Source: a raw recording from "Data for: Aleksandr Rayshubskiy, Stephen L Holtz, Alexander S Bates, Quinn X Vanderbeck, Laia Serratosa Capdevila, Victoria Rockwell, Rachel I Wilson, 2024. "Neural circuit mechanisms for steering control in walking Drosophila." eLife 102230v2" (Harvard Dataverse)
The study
The authors study brain circuits that control steering in walking Drosophila. This part of the deposit holds 177 volumetric two-photon trials of the central complex, from four experimental and four control flies. Names suggest pump puffs (presumably ATP) meant to activate P-EN1 neurons through the ATP-gated channel P2X2 while E-PG compass neurons are imaged; controls lack the P-EN1 driver. All of this is inferred.

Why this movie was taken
It is one trial of that collection, not chosen for its content, so it may be uneventful. Experimental fly 23, inferred to be tethered on a ball, with GCaMP6f in E-PG neurons and P2X2 in P-EN1. No puff is logged; whether this was a deliberate baseline is not stated. Top: green, channel 1 (inferred GCaMP6f); magenta, red detector, source unknown. Bottom: green dF/F, black-red-yellow-white, 0 to 1.0, relative to each pixel's 20th percentile. 250 frames, 0.2421 s each, 0 to 60.5 s. Each frame averages 3 volumes of 16 planes (nominal step 5 µm), so depths overlap; smoothed, no motion correction, so brain movement can change dF/F. Mottling in dim recordings is mostly noise. Neuropil, orientation and scale are not given; walking is not shown.

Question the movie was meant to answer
Without a logged puff, does the green signal change over the minute, and if so where and when?

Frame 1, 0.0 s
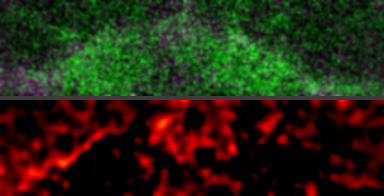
E-PG compass neurons encode the fly's heading. In other work, each collects input in a wedge of the ring-shaped ellipsoid body and sends an axon to a glomerulus of the protocerebral bridge, and calcium across the population forms a single bump that moves around the ellipsoid body as the fly turns [PMC5440168]. P-EN neurons, which combine heading with turning velocity, return from bridge to neighbouring ellipsoid-body sectors and push the bump around. P2X2 in P-EN1 would let an ATP puff drive that push artificially. With no puff logged here, the trial probably asks what the compass does on its own.

At the start, E-PG neurites carry resting GCaMP6f signal in two broad lobes flanking a dimmer midline. This dome is probably the upper part of the ellipsoid body seen obliquely, with the rest of the ring cut off below: sister recordings framed in the same way show one unpaired bump on a similar dome. A bump here therefore needs no partner in the other lobe, and could lie outside the field.

No compact bump stands out. The whole dome is about 12% dimmer than usual and its edges are blurred in this first frame, so low dF/F inside the lobes says little about E-PG firing. The strongest dF/F follows the outer edge of one flank as a thin oblique band, which suggests a slightly displaced brain.

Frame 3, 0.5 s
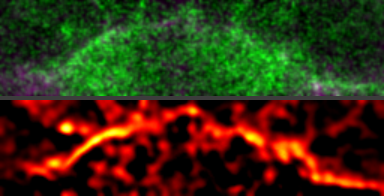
The brain moves toward the crest of the dome, and the E-PG compass shows no clear change in activity. Over the first half second the neuropil first leans slightly toward one flank, then slides crestward by about 2% of the dome's width, and the red detector records the same shift. High dF/F accordingly strengthens first along that flank, then by 0.5 s traces almost the whole outer border, over the midline and down the other flank. The lobe interiors gain only weak, patchy signal. E-PG neurons carrying a heading bump should brighten a limited sector of the ring, not its margin.

Matching movement in both detectors means that brighter edge tissue has entered normally dim pixels; calcium would change the GCaMP6f signal alone. Muscle contraction as the fly walks or moves its proboscis could cause this, but neither is visible.

A compact spot outside the first flank appears with the outline. It is probably a neurite or cell body that is visible throughout and is carried crestward with the rest: once the shift is allowed for, its own signal is unchanged.

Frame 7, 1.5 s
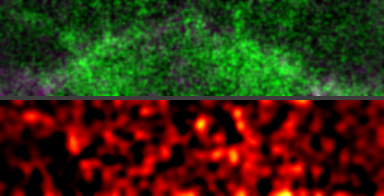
The brain swings back through its usual position, while the E-PG compass still shows no clear bump. The raised dF/F along the margin persists at 0.7 s, when the neuropil is still displaced toward the crest, then breaks up by 1.0 s as roughly half of that shift is undone. By 1.5 s the outline is almost lost in mottling and the neuropil has passed slightly beyond rest, inward and toward the second flank, yet the resting GCaMP6f signal still fills both lobes. GCaMP6f in E-PG neurons could also decay within about a second, so the timing alone does not rule out calcium. The shape and the matching shift in the red detector do: a heading bump should fade from one sector, not from an entire outline.

As the margin fades, a thin strand rising from one lobe stands out, probably a neurite carried sideways with the tissue. The interior of that lobe, dark at 0.7 s, now carries weak, patchy dF/F. This could be returning tissue or slight E-PG activity, but it is no stronger than the mottling elsewhere.

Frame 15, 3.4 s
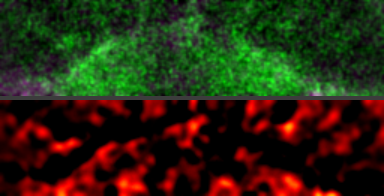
The brain is now pulled inward, away from the crest, twice, and the E-PG compass still shows no convincing bump. A first pull of about 1% of the dome's width peaks at 1.7 to 1.9 s, with a dark gap along the outside of the first flank, and has eased by 2.2 s. After about half a second of mottling, a stronger pull builds: by 3.2 s a continuous dark band lies along the outer border on both flanks, and at 3.4 s the neuropil is displaced by about 2% of the dome's width. The same border was raised at 0.5 s, when the tissue had moved the other way. A bright spot at the foot of the second flank at 3.2 s sits where the red detector is also bright, again pointing to displaced structure.

Inside the dome, weak dF/F gathers low in both lobes by 3.4 s. These patches are broad, only just appearing, and coincide with the shift. In a ring that normally holds one bump, two similar patches are better explained by displaced brighter tissue than by E-PG calcium entry.

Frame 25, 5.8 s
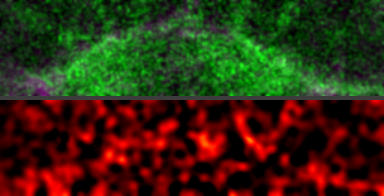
The brain jerks inward and recovers several times, and the E-PG compass still shows no bump that outlasts these movements. The pull seen at 3.4 s is almost released by 3.6 s, then returns at 3.9 s and peaks at 4.1 s at about 3% of the dome's width, with a sideways lurch toward the first flank. Dark bands then widen outside both flanks while thin raised lines run just inside them and over the crest. Such paired losses and gains along one edge are what a displaced neuropil margin produces. By 4.6 s dF/F is back to even mottling. Two further inward pulls, at 5.1 and 5.6 s, each reach about 2%, with a partial release between them. Repeated brief pulls up to about a second apart would suit muscle contraction, though none is visible.

The low patches at 3.4 s did not persist, which weakens the case for E-PG calcium entry there. The broad rise within the first lobe at 5.1 s also accompanies a pull. By 5.8 s the inward pull is gone and only a small lean toward the second flank remains, which would place that flank's edge where a streak appears. A new patch near the midline is too brief to call activity.

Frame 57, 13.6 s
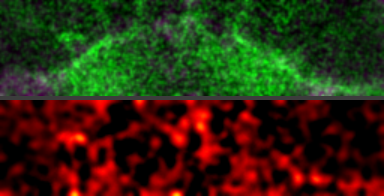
The E-PG compass still shows no lasting, localised calcium rise, while the brain ends its run of jerks and then lies quiet. At 6.1 and 6.3 s it is pulled inward again, by nearly 2% of the dome's width, leaving dark bands outside the flanks. By 6.8 s it has swung the other way, and until 7.0 s it sits about 1% toward the crest, with dF/F tracing both flanks and the second flank's foot. The outline is gone by 7.3 s. From then to 13.6 s the neuropil hardly moves, apart from a slight lean that relaxes slowly, and small patches appear in different places without a traceable path, as noise would.

At 13.6 s, dF/F is raised near the midline crest and in the compact structure outside the first flank. The brain is not measurably displaced then, so movement does not explain them; both are weak enough to be noise, though brief calcium entry remains possible.

In other work, the E-PG bump can hold its position without visual or self-motion cues [PMC5440168]. Its absence here therefore need not mean a silent compass. The bump could sit in the part of the ring outside the field, or stay so still that it becomes part of each pixel's own baseline.

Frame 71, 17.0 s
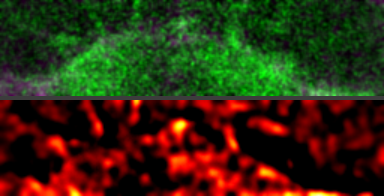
After more than nine quiet seconds the brain is pulled again, and just before it moves one E-PG sector gives a brief, weak rise. The crest and compact patches from 13.6 s do not last, and through 15.8 s dF/F is shifting mottling. At 16.3 s a patch lights in the inner part of the second lobe, about 16% above its usual signal and before any border loss, and part of it remains over the next half second. That decay would suit GCaMP6f, so this is among the better candidates for E-PG calcium, but a single event this size is close to the strongest noise in the recording.

By 16.5 s the outer borders darken while dF/F rises broadly across the lower interior of both lobes, as at 3.4 s, so displaced tissue is the likelier source. By 17.0 s the neuropil is displaced inward and toward the first flank, by nearly 2% of the dome's width in each direction. The loss becomes lopsided: a wide dark band lies outside the second flank, with a raised line just inside it and a bright foot. The bright crest spot and oblique strand match structures visible in the GCaMP6f channel, which have moved with the rest.

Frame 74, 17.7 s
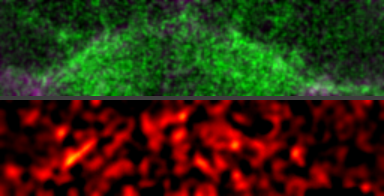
The brain's pull turns from inward to sideways and then releases within a quarter second, and the E-PG compass still shows no lasting bump. At 17.3 s the inward part has begun to ease while the sideways part peaks at about 2.5% of the dome's width, toward the first flank. A dark band remains outside the second flank, with the neuropil edge and a forked strand, probably a neurite, raised just inside it. By 17.5 s most of this displacement is gone, a return about as quick as after 4.1 s.

At 17.3 s two adjoining dF/F patches appear on the inner side of the second lobe, near the midline. Sliding that lobe into normally dimmer midline pixels accounts for about half of their rise. The remainder lasts one frame and could be noise, or a brief E-PG calcium transient; the lack of a partner in the other lobe does not count against it, since the ellipsoid body normally carries a single bump.

At 17.7 s an oblique streak follows the first flank's edge. The brain still leans slightly that way, so the streak probably marks incomplete return rather than rebound or firing.

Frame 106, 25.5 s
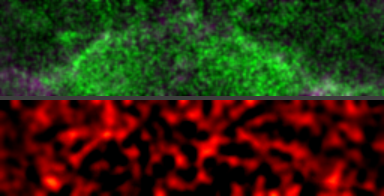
The E-PG compass still forms no sustained bump, although one lobe gives a weak candidate while the brain is still. At 20.4 s, dF/F traces one flank toward the crest and a shorter stretch of the opposite flank as the neuropil moves very slightly crestward. That outline is gone by 20.7 s.

At 21.6 and 21.9 s a broad patch lies in the inner part of the second lobe, and at 22.8 s a more compact one sits lower in the same lobe. The brain shows no displacement beyond its usual jitter at these times, so movement does not account for either. E-PG calcium entry could produce them, and a single patch is what the ellipsoid body should show. Two things argue against it: the patches rise only about 8 to 18%, little above the noise, and the later one drops from its peak to baseline within one frame, faster than GCaMP6f usually clears calcium. They also do not trace a continuous path. By 24.3 s this candidate has dispersed.

At 25.5 s faint margin lines return as the neuropil edges crestward again, and weak signal near the midline is no stronger than earlier mottling. This favours noise and small movements over stable heading activity.

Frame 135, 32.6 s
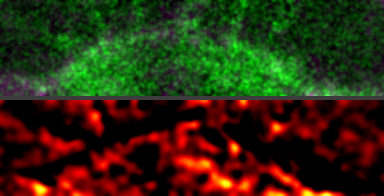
The brain makes a small double movement, rests for about six seconds, then pulls hard again, and the E-PG compass still shows no bump separable from movement. Around 26.0 s the neuropil shifts crestward by almost 1% of the dome's width, lighting parts of both flanks and the crest, and at 26.5 s it jerks inward by about 1% for a single frame. From 26.7 to 32.3 s it is still, and weak dF/F patches near the crest and in either lobe fail to hold a place or trace a path, so sustained E-PG firing is unlikely there.

At 32.6 s dark bands again lie outside both flanks, wider along the second, with a raised line and bright feet just inside: the brain has moved inward by about 2% and has begun to slide toward the first flank. The strongest dF/F runs obliquely along the inner, lower side of the second lobe, whose resting GCaMP6f signal also reaches farther into the dim midline. The slide accounts for somewhat more than half of this rise, which strengthens the motion explanation offered at 17.3 s; what remains is close to noise, so E-PG calcium entry is not needed to explain it.

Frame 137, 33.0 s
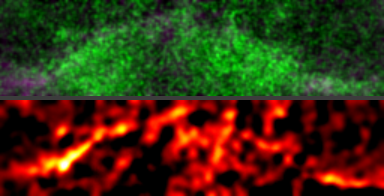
The brain slides farther sideways and then springs past its usual position within about a quarter second, and the E-PG compass still shows no bump separable from that swing. At 32.8 s the inward pull is held while the shift toward the first flank doubles; the dark bands widen and the feet stay bright. By 33.0 s the neuropil has swung to the crest side of its resting place, a travel of more than 3% of the dome's width. The first flank's border accordingly switches from loss to the strongest dF/F in the field, continuing in broken form toward the crest, while the opposite foot is raised along a line closer to the crest than before. Such a fast reversal along an edge fits recoil after a muscle pull, though no muscle is visible.

The second lobe's inner side stays raised throughout, but its oblique band breaks up and a steeper streak replaces it nearer the midline. At 32.8 s the displacement alone predicts the whole of this inner rise. At 33.0 s much of the sideways shift remains, which would raise both the first flank's outer edge and this inner edge. E-PG calcium entry is therefore not needed, although a small contribution cannot be excluded.

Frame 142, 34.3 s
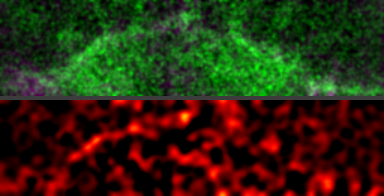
The brain probably stays displaced toward the arch's crest for about another half second and then settles, with no E-PG heading bump emerging. Through 33.5 s dF/F traces the first flank and crest, and by 33.3 s it has spread along the opposite flank's upper edge and foot. The steep streak on the inner side of that lobe is lost as this edge appears, which suits the sideways offset easing while the outward or focal shift remains.

A compact spot outside the first flank returns at 33.5 s over structure visible in the green channel. Its recurrence with the outline, as at 0.5 s, favours a neurite or cell body moved into view over its own calcium entry.

The outline weakens at 33.8 s, and by 34.3 s only a thin line on the first flank and a small crest spot remain. A displacement held this long fits simple recoil, suggested at 33.0 s, less well; a second muscle pull or slow relaxation is likelier. Weak interior patches keep changing place, so sustained firing is not resolved.

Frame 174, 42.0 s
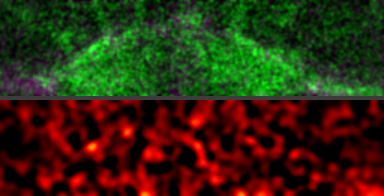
The E-PG compass still shows no sustained bump, and the brain is much quieter than in the preceding two seconds. The flank outline left at 34.3 s is gone by 35.5 s, so the long displacement has ended. From then to 42.0 s the neuropil strays by less than about half a percent of the dome's width.

The clearest later change, at 36.9 s, is a dF/F streak along the strand rising from the upper corner of the second lobe, continuing to a spot on that lobe's border, with a broader, weaker rise around the opposite flank. Calcium entering an E-PG neurite could light up such a strand. Its match to structure visible in the GCaMP6f channel, with both margins raised together and a very slight crestward drift in both detectors, makes displacement as likely. By 38.1 s the streak has broken into scattered spots, and by 39.4 s only mottling remains.

At 42.0 s a short curved streak lies on the inner side of the second lobe. It is no stronger than earlier transient patches. The resting GCaMP6f signal stays within a few percent of its usual level in both lobes, so any E-PG activity here is too weak or too brief to resolve.

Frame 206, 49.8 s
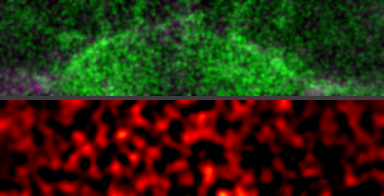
The brain makes another inward and sideways pull midway through this interval, and the E-PG compass still shows no bump separable from it. The curved streak seen at 42.0 s does not last. At 44.5 s dF/F briefly outlines both flanks and the second flank's foot as the neuropil edges crestward, and this fades by 44.7 s.

The pull begins at 45.7 s and is inward first. At 45.9 s a wide dark band lies outside the second flank, while an oblique patch crosses from the midline into the lower, inner side of the second lobe. Neuropil sliding into dimmer pixels accounts for only part of this patch; the rest lasts one frame and is little above noise, so a brief E-PG transient is possible but not shown. At 46.2 s the movement turns sideways and peaks at 2% of the dome's width toward the first flank, lighting that flank's edge and the strand on the other side, the same order of inward then sideways as at 17.0 to 17.3 and 32.6 to 32.8 s.

The streak that stays along the first flank to 47.1 s fits incomplete return with a slight outward swing. A crest spot at 48.6 s is brief, and by 49.8 s only weak mottling remains, so the tissue has settled without leaving sustained activity.

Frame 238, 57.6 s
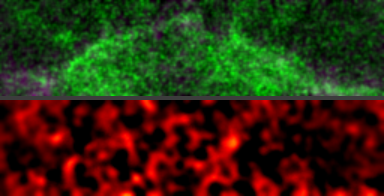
The brain makes one small outward shift and a few fainter movements, and the E-PG compass still forms no sustained bump. At 52.5 to 52.7 s the neuropil sits nearly 1% of the dome's width toward the crest, and dF/F traces the first flank from foot to upper edge, together with the opposite foot and a broad patch near the midline. By 53.7 s these are lost in mottling. The first flank lights again, faintly at 54.9 s and clearly at 56.4 s, when the crestward movement is barely larger than the usual jitter, and fades by 57.6 s. Between them, at 55.4 s, the brain dips slightly inward.

A small spot near the upper inner corner of the second lobe, at the base of its strand, seems to recur at 52.5, 54.9, 56.4 and 57.6 s. Once the movements are allowed for, the first three do not exceed noise, so the recurrence is mostly an edge effect. Only the one at 57.6 s stands slightly above it, without any measurable shift, and it lasts a single frame. Noise is the simplest account, and a very brief E-PG calcium entry is possible.

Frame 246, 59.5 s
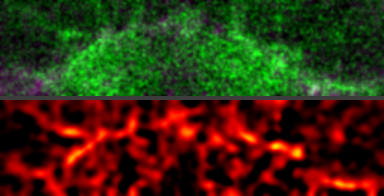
The brain probably makes another outward or focal shift as the trial nears its end, and the E-PG compass still forms no sustained bump. The spot at the strand's base is lost by 57.8 s, and a brief patch along the first flank at 58.3 s does not last, leaving only mottling at 58.8 s. That weakens the case for persistent E-PG firing at either site.

By 59.3 s dF/F begins to rise along the first flank, with two compact spots near the upper inner corner of the other lobe. These could be brief E-PG calcium entry, but they vanish by 59.5 s, when a thin line follows both flanks, the crest and the second flank's foot. The neurite-like structure outside the first flank brightens too, while the lobe interiors stay weak and patchy. Both outer borders rising together repeats the outline at 0.5 and 33.3 s, so moving tissue remains the best account. Without a logged puff, the clearest green changes so far are these transient edge events; weak heading activity could still be hidden beneath them.

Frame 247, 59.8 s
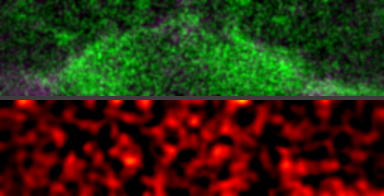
The brain has sprung back to its usual position, and the E-PG compass is again without a resolvable bump. The dF/F line that followed both flanks and the crest at 59.5 s is gone one frame later, as is the signal in the neurite-like structure outside the first flank, while resting GCaMP6f signal still fills both lobes and the neuropil has returned to rest. Calcium bound to GCaMP6f usually takes several hundred milliseconds to clear, so losing a whole outline within about a quarter second suits tissue sliding back better than E-PG neurons falling silent together. Only the second flank's foot keeps a weak, diffuse rise.

With the outline gone, a small patch appears in the inner part of the first lobe and a weaker one in the second, near the midline. The ellipsoid body normally carries a single bump, so a pair in opposite lobes is not what heading activity should look like. Both are new in this frame and barely exceed the mottling, so noise is the likelier source.

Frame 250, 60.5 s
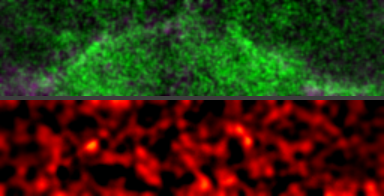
The E-PG compass ends the minute without a resolved heading bump. The weak patches at 59.8 s do not last. At 60.0 s a stronger forked patch appears near the midline while the brain is still, and it is gone by 60.3 s, faster than GCaMP6f usually clears calcium, so noise in dim tissue is likelier than E-PG firing, though a small transient is possible.

At 60.5 s a spot on the first flank's upper edge and a short streak at the base of the second lobe's strand rise together. Both sit on edges visible in the GCaMP6f channel, but the neuropil shows no measurable shift in either detector, so displacement is not supported here. They are close to noise level, and the trial ends before persistence can be tested.

Resting GCaMP6f signal still fills both lobes, and their balance has stayed within a few percent throughout. Over the minute, the clearest GCaMP6f changes were brief, recurrent and along neuropil margins, and they match movement of the brain. A weak bump, one that never moved, or one in the part of the ring outside the field could still have been missed.

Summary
E-PG compass neurons represent heading. In other work, their activity forms a single bump in the ellipsoid body that is pushed around as the fly turns, partly by P-EN neurons [PMC5440168]. With no logged puff, P2X2 should leave P-EN1 undriven here.

Resting GCaMP6f signal filled two E-PG lobes throughout the minute. They are probably the upper part of the ellipsoid body seen obliquely, because sister recordings framed alike show one unpaired bump on a similar dome. No such bump was resolved here. Instead, the brain moved repeatedly, by up to about 3% of the dome's width, and the red detector recorded the same shifts. The neuropil border brightened when the brain moved toward the crest, around 0.5, 6.8–7.0, 33.0–33.5, 52.5 and 59.5 s. It lost signal when the brain was pulled inward: several times between 1.7 and 6.3 s, and at 16.5–17.3, 32.6–32.8 and 45.7–45.9 s. At 17.3, 32.6 and 45.9 s, patches also appeared on the inner side of the second lobe, partly because brighter tissue slid toward the dim midline. Between movements, weak dF/F changed place like noise. The trial ended at 60.5 s with only small spots at neuropil edges.

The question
The movie answers the question partly. The GCaMP6f signal does change without a logged puff, but the clearest changes are brief and follow the outer borders, crest and feet, or the inner side of the second lobe. The 0.5, 4.1, 32.6–33.3 and 59.5 s frames show this best. They coincide with measured brain displacement, and the whole outline vanished between 59.5 and 59.8 s as the tissue returned to rest.

With movement allowed for, the main parts of both lobes stayed within about 8% of their usual signal over any five seconds, and local signal had almost no memory from frame to frame. A moving bump of about 10% in the imaged tissue should have stood out; sister recordings, from experimental and control flies that did receive puffs, showed rises near 100% or more. Weaker activity, a bump that stayed in one place and so became part of the baseline, or one in the part of the ring outside the field cannot be excluded. An unlogged puff cannot be excluded either.

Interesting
First, four pulls, peaking near 4.1, 17, 32.8 and 46 s, shared a sideways lurch toward the first flank, and in the last three it peaked about a quarter to half a second after the inward pull. This repeated sequence suggests the same muscles contracting each time, perhaps for proboscis movement or grooming. I am confident of the motion but not of its cause, and four events are too few to establish a rhythm. Only the one near 33 s was followed by a strong outward swing. Synchronised face and leg video, or immobilising head muscles, would test it.

Second, the inner part of the second lobe rose by about 16% at 16.3 s, just before a pull, and more weakly or briefly at 21.6 and 22.8 s while the brain was still. Movement does not explain these. They could be weak E-PG activity, but confidence is low, because they are close to noise and the one at 22.8 s ended faster than GCaMP6f usually decays. Motion-corrected, plane-by-plane analysis against ball rotation would test this, ideally with an activity-independent marker in E-PG neurons.

Third, a compact structure outside the first flank gave dF/F with the outline at 0.5, 33.5 and 59.5 s. Its own signal hardly changed once the shift was allowed for, so it is probably a neurite or cell body carried along by the brain. A high-resolution stack would identify it.

